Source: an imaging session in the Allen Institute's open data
# The VIP cells that come on as a mouse winds down

VIP interneurons are known as the cortex's arousal cells, most active when an animal runs. In the visual cortex of this mouse, most behaved that way. But half of those nearest the surface did the opposite. While pictures flashed, they were nearly silent during running, and they burst together when the mouse sat still and its pupil shrank.

Running alone did not explain their silence, because on a blank screen many were active during running too. What held them down seems to be the combination of an alert animal and something to look at. And when the pupil was smallest, the whole VIP population lost one of its best-known signals, the rise that follows a missing picture.

## The circuit and the experiment

VIP cells are inhibitory neurons named for a peptide they make, vasoactive intestinal peptide. Other work shows that they inhibit somatostatin (SST) interneurons, which in turn inhibit excitatory pyramidal cells. Active VIP cells can therefore release a brake on the cortex. SST cells also inhibit VIP cells, and the two have opposite tastes: high-contrast patterns excite SST cells and suppress many VIP cells (Millman et al., 2020, eLife).

This Allen Institute session followed 105 VIP cells for 75 minutes in one seven-month-old male mouse, head-fixed on a running wheel. Of these, 48 lay in primary visual cortex (V1) and 57 in the neighbouring lateromedial area (LM), at depths of 75 to 300 µm. A fluorescent calcium indicator reported their activity about 11 times a second. Activity is given here as percent fluorescence above each cell's baseline, a scale on which quiet cells read about 10%. Differences are given in percentage points.

The mouse had been trained to lick when a repeating picture changed. On this day the spout was withdrawn and it simply watched. For an hour, one of eight natural pictures flashed for a quarter of a second, with half a second of grey between flashes. The picture changed 357 times, and 184 flashes were omitted. These were not the training pictures, but the mouse had seen them in five earlier sessions. Five minutes of grey screen came before and after, and ten showings of a short film ended the session.

With nothing to earn, the mouse ran for about 40% of the hour and otherwise sat still. During stillness its pupil swelled and shrank in slow waves, with troughs typically 27 seconds apart. That still time divides into thirds, with small, middle and large pupils, typically 48%, 60% and 70% of the width during running. A small pupil is taken here to mean low arousal. Brain waves were not recorded, so whether the mouse dozed is unknown.

## 1. Rest cells lie near the surface

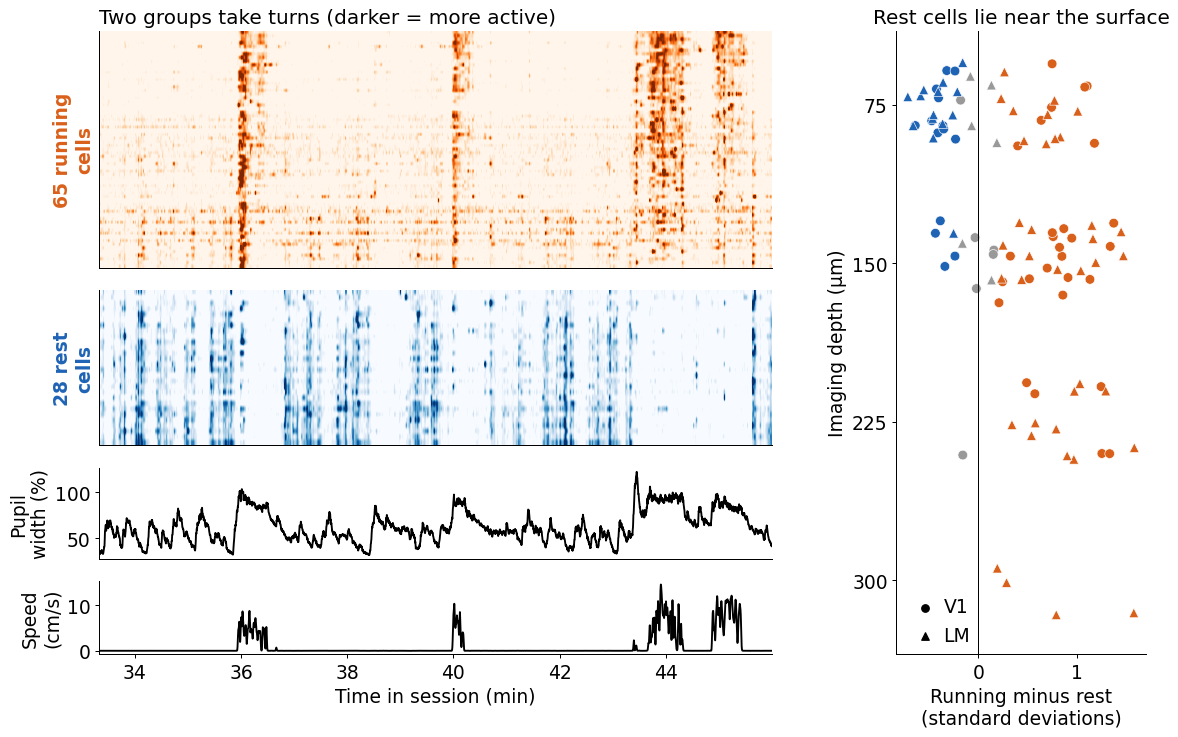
*Left: about 13 minutes of the picture sequence, one row per cell. Pupil width is relative to running. Right: the effect of running on each cell, with points spread vertically around four imaging depths. Grey cells showed no clear effect.*

During the pictures, 65 cells were reliably more active in running than at rest, by a median of 19 points. Call them running cells. Another 28, the rest cells, were reliably less active in running, by a median of 11 points. Twelve showed no clear effect. The trait was stable: 100 of the 105 cells leaned the same way in the earlier and later halves of the period when running and rest alternated.

Depth predicted a cell's group. Rest cells made up 23 of 45 cells at 75 µm, around the border of layers 1 and 2. They were 5 of 40 at 150 µm and none of the 20 deeper cells. The shallowest level looked the same in both areas, with 10 rest cells out of 18 in V1 and 13 out of 27 in LM.

Running can shift the brain out of focus, but that is a poor explanation here. The two kinds of cell were intermingled at the same depth, and rest cells produced discrete bursts while the mouse was motionless. Allowing for measured sideways movement of the image left at least 22 of the 28 still favouring rest. The surrounding tissue changed in the same direction as the cells, but typically by an eighth as much or less. The exact count is less firm than the pattern. Measures that discard slow changes find 12 to 21 rest cells, still almost all at 75 µm.

A known cell type partly fits this description. Bugeon et al. (2022, Nature) identified recorded V1 interneurons by their genes. VIP cells were more active during running, except for a putative layer 1 type, Vip-Reln, which did the reverse. The rest cells may be that type, although no genes were measured here. The match is imperfect, because that study used a blank screen, on which many rest cells here were active during running.

## 2. One group follows the pupil, the other follows running

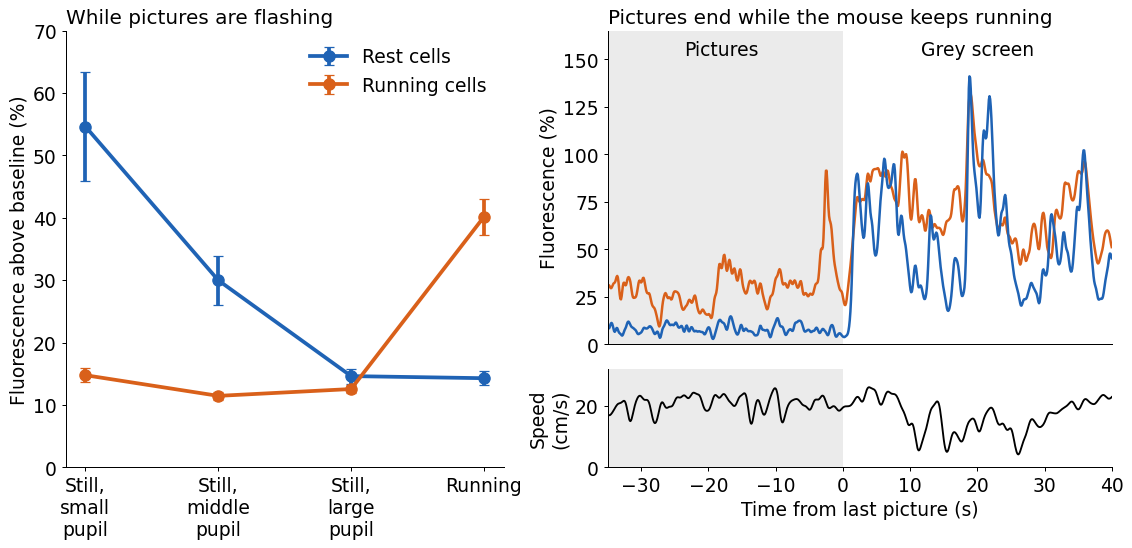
*Left: mean activity in four states, with standard errors across cells. Right: the means of the same two groups at the end of the picture sequence, discussed in the next section.*

The two groups were not mirror images. Rest cells averaged 55% with a small pupil, 30% with a middle pupil and 15% with a large one. Running took them no lower, at 14%. Their whole decline therefore happened before the mouse took a step. Running cells stayed at 11–15% in all three still states, then jumped to 40% during running.

The transitions showed the same asymmetry. Across 14 starts of running, rest cells had already fallen from 31% to 14% before the wheel moved. Running cells rose from 15% to 55% in the seconds after it moved. After 13 stops, running cells faded within several seconds, whereas rest cells took a median of 15 seconds to resume bursting. Bouts thus ended with a gap in which both groups were quiet.

During stillness, all 28 rest cells grew more active as the pupil narrowed, with a median correlation of −0.41. So did 20 of the running cells and 11 of the 12 undecided ones. The groups are probably two ends of a continuum, with some cells active at both extremes of arousal.

Rest cells also burst together across areas. Their average activity in V1 and in LM correlated at 0.83, and still at 0.76 once pupil size and the pictures were accounted for. Running cells were coupled too, at about 0.7. This suggests a shared input that fluctuates faster than the pupil, or the direct connections between the areas. Nothing suggested that the two groups silence each other. Within rest, or within running, their averages rose and fell together, with correlations of about 0.5.

Neuromodulators are plausible causes. Pupil size tracks the activity of noradrenaline and acetylcholine fibres in cortex, and acetylcholine fibres stay active through locomotion (Reimer et al., 2016, Nature Communications). Bugeon et al. found that interneuron types favouring rest express more of the inhibitory acetylcholine receptors. Opposite responses to one chemical signal could thus separate the groups, but the next result shows that this cannot be the whole story.

## 3. Many rest cells fire during running if the screen is blank

When the hour of pictures ended, the mouse was running, and it kept running. Within two seconds the rest cells' average shot up. It rose from 8% in the preceding half minute to 58% in the following one. Only about half of the cells rose clearly, however. Four supplied more than half of the increase, and the median cell reached about 20%. Pupil width was unchanged, and the mouse slowed only from 21 to 16 cm/s. Running cells rose as well, from 31% to 74%.

Longer stretches at closely matched speeds agree. At the start of the session, rest cells averaged 75% on grey and 20% during the first pictures. At the end, they averaged 13% during pictures and 44% on grey. Because the order was reversed, fading of the indicator cannot explain both. Eighteen rest cells were more active on grey at both ends, and one was less active at both.

This sustained suppression belonged mainly to the upper cortex. At 75–150 µm, 60 of 85 cells preferred grey at both ends, and 4 preferred pictures. Deeper down, the split was 7 against 7 among 20 cells.

The film first excited the population, more than doubling its activity for five seconds, and then suppressed it widely. After the first showing, 97 of 105 cells were less active than on the preceding grey, although the mouse still ran. Deeper cells followed its content, while the shallowest, nearly silent, hardly did. The median correlation between responses to alternate showings was 0.07 at 75 µm, 0.36 at 150 µm and 0.45 below that.

One possible explanation is that pictures recruit inhibition onto shallow VIP cells, perhaps from SST cells, and that arousal strengthens it. Running is known to raise SST activity during visual stimulation while having little effect in darkness (Pakan et al., 2016, eLife). On this account, rest cells escape when the pictures stop, and partly escape when arousal falls. An optical explanation also remains open, since a small pupil admits less light and may weaken the pictures' effect.

The suppression could be overridden. The largest burst of the session came during the film, about ten seconds after the mouse resumed running from a pause, and it swept up both groups. Its cause is unknown.

## 4. Flashes mostly suppress, but running sets V1 apart from LM

VIP cells are known to be excited by novel pictures. With familiar pictures they instead climb during the grey gaps and fall at each flash (Garrett et al., 2020, eLife). After five earlier sessions, these pictures produced the familiar pattern. Flashes reliably suppressed 62 cells and excited only 7. Suppressed cells peaked as the picture appeared and reached their low point about 0.4 seconds later.

Over the hour, flashes suppressed 45 of 57 cells in LM, but only 17 of 48 in V1. The difference arose mainly during running. At rest, the median dips were similar, 1.5 points in LM and 1.2 in V1. During running, the median LM cell dipped by 2.8 points, whereas the median V1 cell rose by 0.9. Ten of the 13 cells that flashes clearly excited during running were in V1. One guess is that running boosts direct visual excitation in upper V1, offsetting the inhibition. Each area was sampled at one site, however, and the two sites may have viewed different parts of the pictures.

The rhythm passed between the groups as the mouse's state changed. With a small pupil, each flash lowered rest cells by 9.1 points and running cells by 1.6. During running, the dip was 4.7 points in running cells and absent on average in rest cells. A population average would show a similar rhythm in both states and hide the change in the cells producing it.

A switch to a different picture added little. During running it raised the population by 2.7 points more than a repeat, with 14 cells responding reliably. At rest it added only 0.2 points.

## 5. The omission response collapses at the lowest arousal

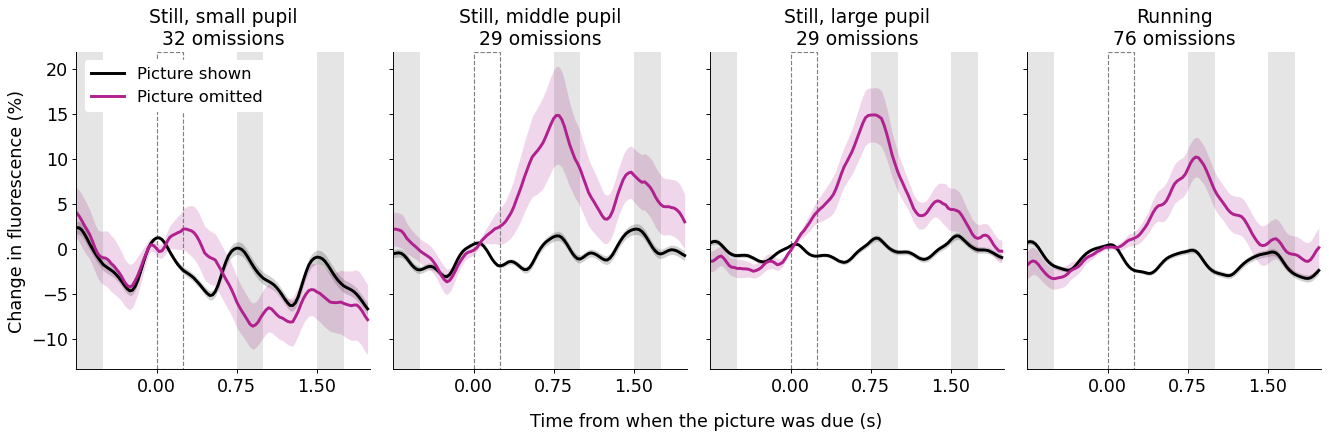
*Average of all 105 cells, with standard errors across trials. Grey bars mark flashes. The dashed box marks the flash that was either shown or omitted.*

When a flash was omitted, VIP activity usually kept climbing until the next picture cut it off. This standard response was reliable in 57 cells over the whole hour. It needed neither reward nor movement. Around the time of the next flash, the population stood 9 points higher than after an ordinary flash during running. In the still mouse it stood 13 points higher with a large pupil and 12 with a middle pupil.

With a small pupil, the rise failed. The population ended 5 points lower than after an ordinary flash, a value not clearly different from zero. Not one cell showed a reliable rise across these 32 omissions, whereas 73 cells did across the 58 omissions in the other two still states. Among all 90 omissions at rest, the response grew with the preceding pupil size, with a rank correlation of 0.52. The loss appeared both early and late in the hour.

The cells had not simply hit a ceiling. A set of 47 running cells was about equally quiet in all three still states. They too lost the response, from about 11 points to zero.

Only the later part of the response was lost. In the first 0.4 seconds, omitted trials ran about 5 points above ordinary ones in every state, although less certainly with a small pupil. Then the states diverged. With a small pupil, rest cells rebounded by 11 points late in the gap after a real picture. Over the same interval after an omitted picture, they fell by 11 points.

This suggests two mechanisms behind similar-looking ramps. In the alert cortex, a steady drive may push VIP cells upward whenever pictures stop inhibiting them, so a longer gap gives a larger rise. At low arousal that drive may be gone, leaving a rebound that each picture has to trigger. Neither mechanism requires the cortex to predict the missing picture. Electrical recordings in the same task likewise found that visual cortical firing ramps straight through an omission without a distinct response to it (Nitzan and Buzsáki, 2025, Science Advances). This session cannot exclude a prediction signal that depends on alertness.

## 6. Running cells carry a coarse, lasting signature of the picture

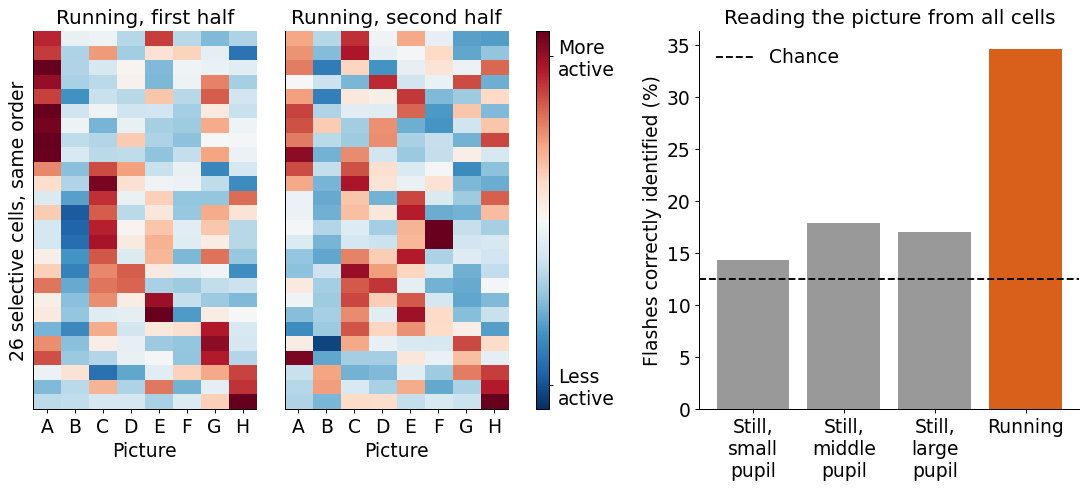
*Left: relative activity for each picture in 26 cells chosen as selective from early running alone. Right: how often the population's activity identified the picture on held-out flashes.*

VIP cells did not treat all pictures alike. During running, 41 cells distinguished among them, including 34 running cells and only 3 rest cells. Their tastes overlapped. Two pictures, labelled A and C in the figure, were the favourites of 24 cells, and picture B gave the lowest activity in 20. The favourites worked differently. Picture A lifted V1 cells at each flash, whereas C caused one of the deepest dips, with high activity in the gaps.

The broad pattern lasted. For the 26 cells that were selective during early running, the eight-picture profile correlated at a median of 0.68 with the profile in late running, typically 48 minutes later. All 26 correlations were positive, whereas shuffled pictures gave a median near zero. Other measures of the response give a median of about 0.5. The single favourite was less secure and stayed the same in only 10 cells. Much of that turnover may be noise, since even interleaved samples of trials agreed on the favourite in only 14.

State mattered more than elapsed time. During running, the population identified a single flash correctly 35% of the time, against a chance level of 12.5%. A readout learned from early running worked about as well on late running, at 36%. During stillness, accuracy fell to 14–18%, with no dependable effect of pupil size. At most about 20 cells still distinguished the pictures at rest.

Running may lift these cells into a range where differences in visual excitation and inhibition show up in their firing, or it may strengthen their visual input. The bursts of the rest cells, though large, carried little information about what was on the screen.

## What this suggests about the circuit

In this one mouse, low arousal did not simply switch VIP cells off. It shifted activity toward a shallow population that burst in step across two areas, said little about the picture, and no longer climbed when a picture was missed. The pupil was never that small on a blank screen, so these bursts may need the flashes as well as low arousal. Running shifted activity toward a population, dominant at greater depths, that carried broadly stable picture preferences.

What this handover does to pyramidal cells is unknown, because only VIP cells were recorded. If rest cells inhibit SST cells as other VIP cells do, they may open the uppermost cortex to internally generated input during quiet periods. If they contact other targets, they may not release the brake at all. Recording SST cells alongside them, with the pupil held at a fixed size, would test whether the pictures' grip on these cells really loosens with arousal.

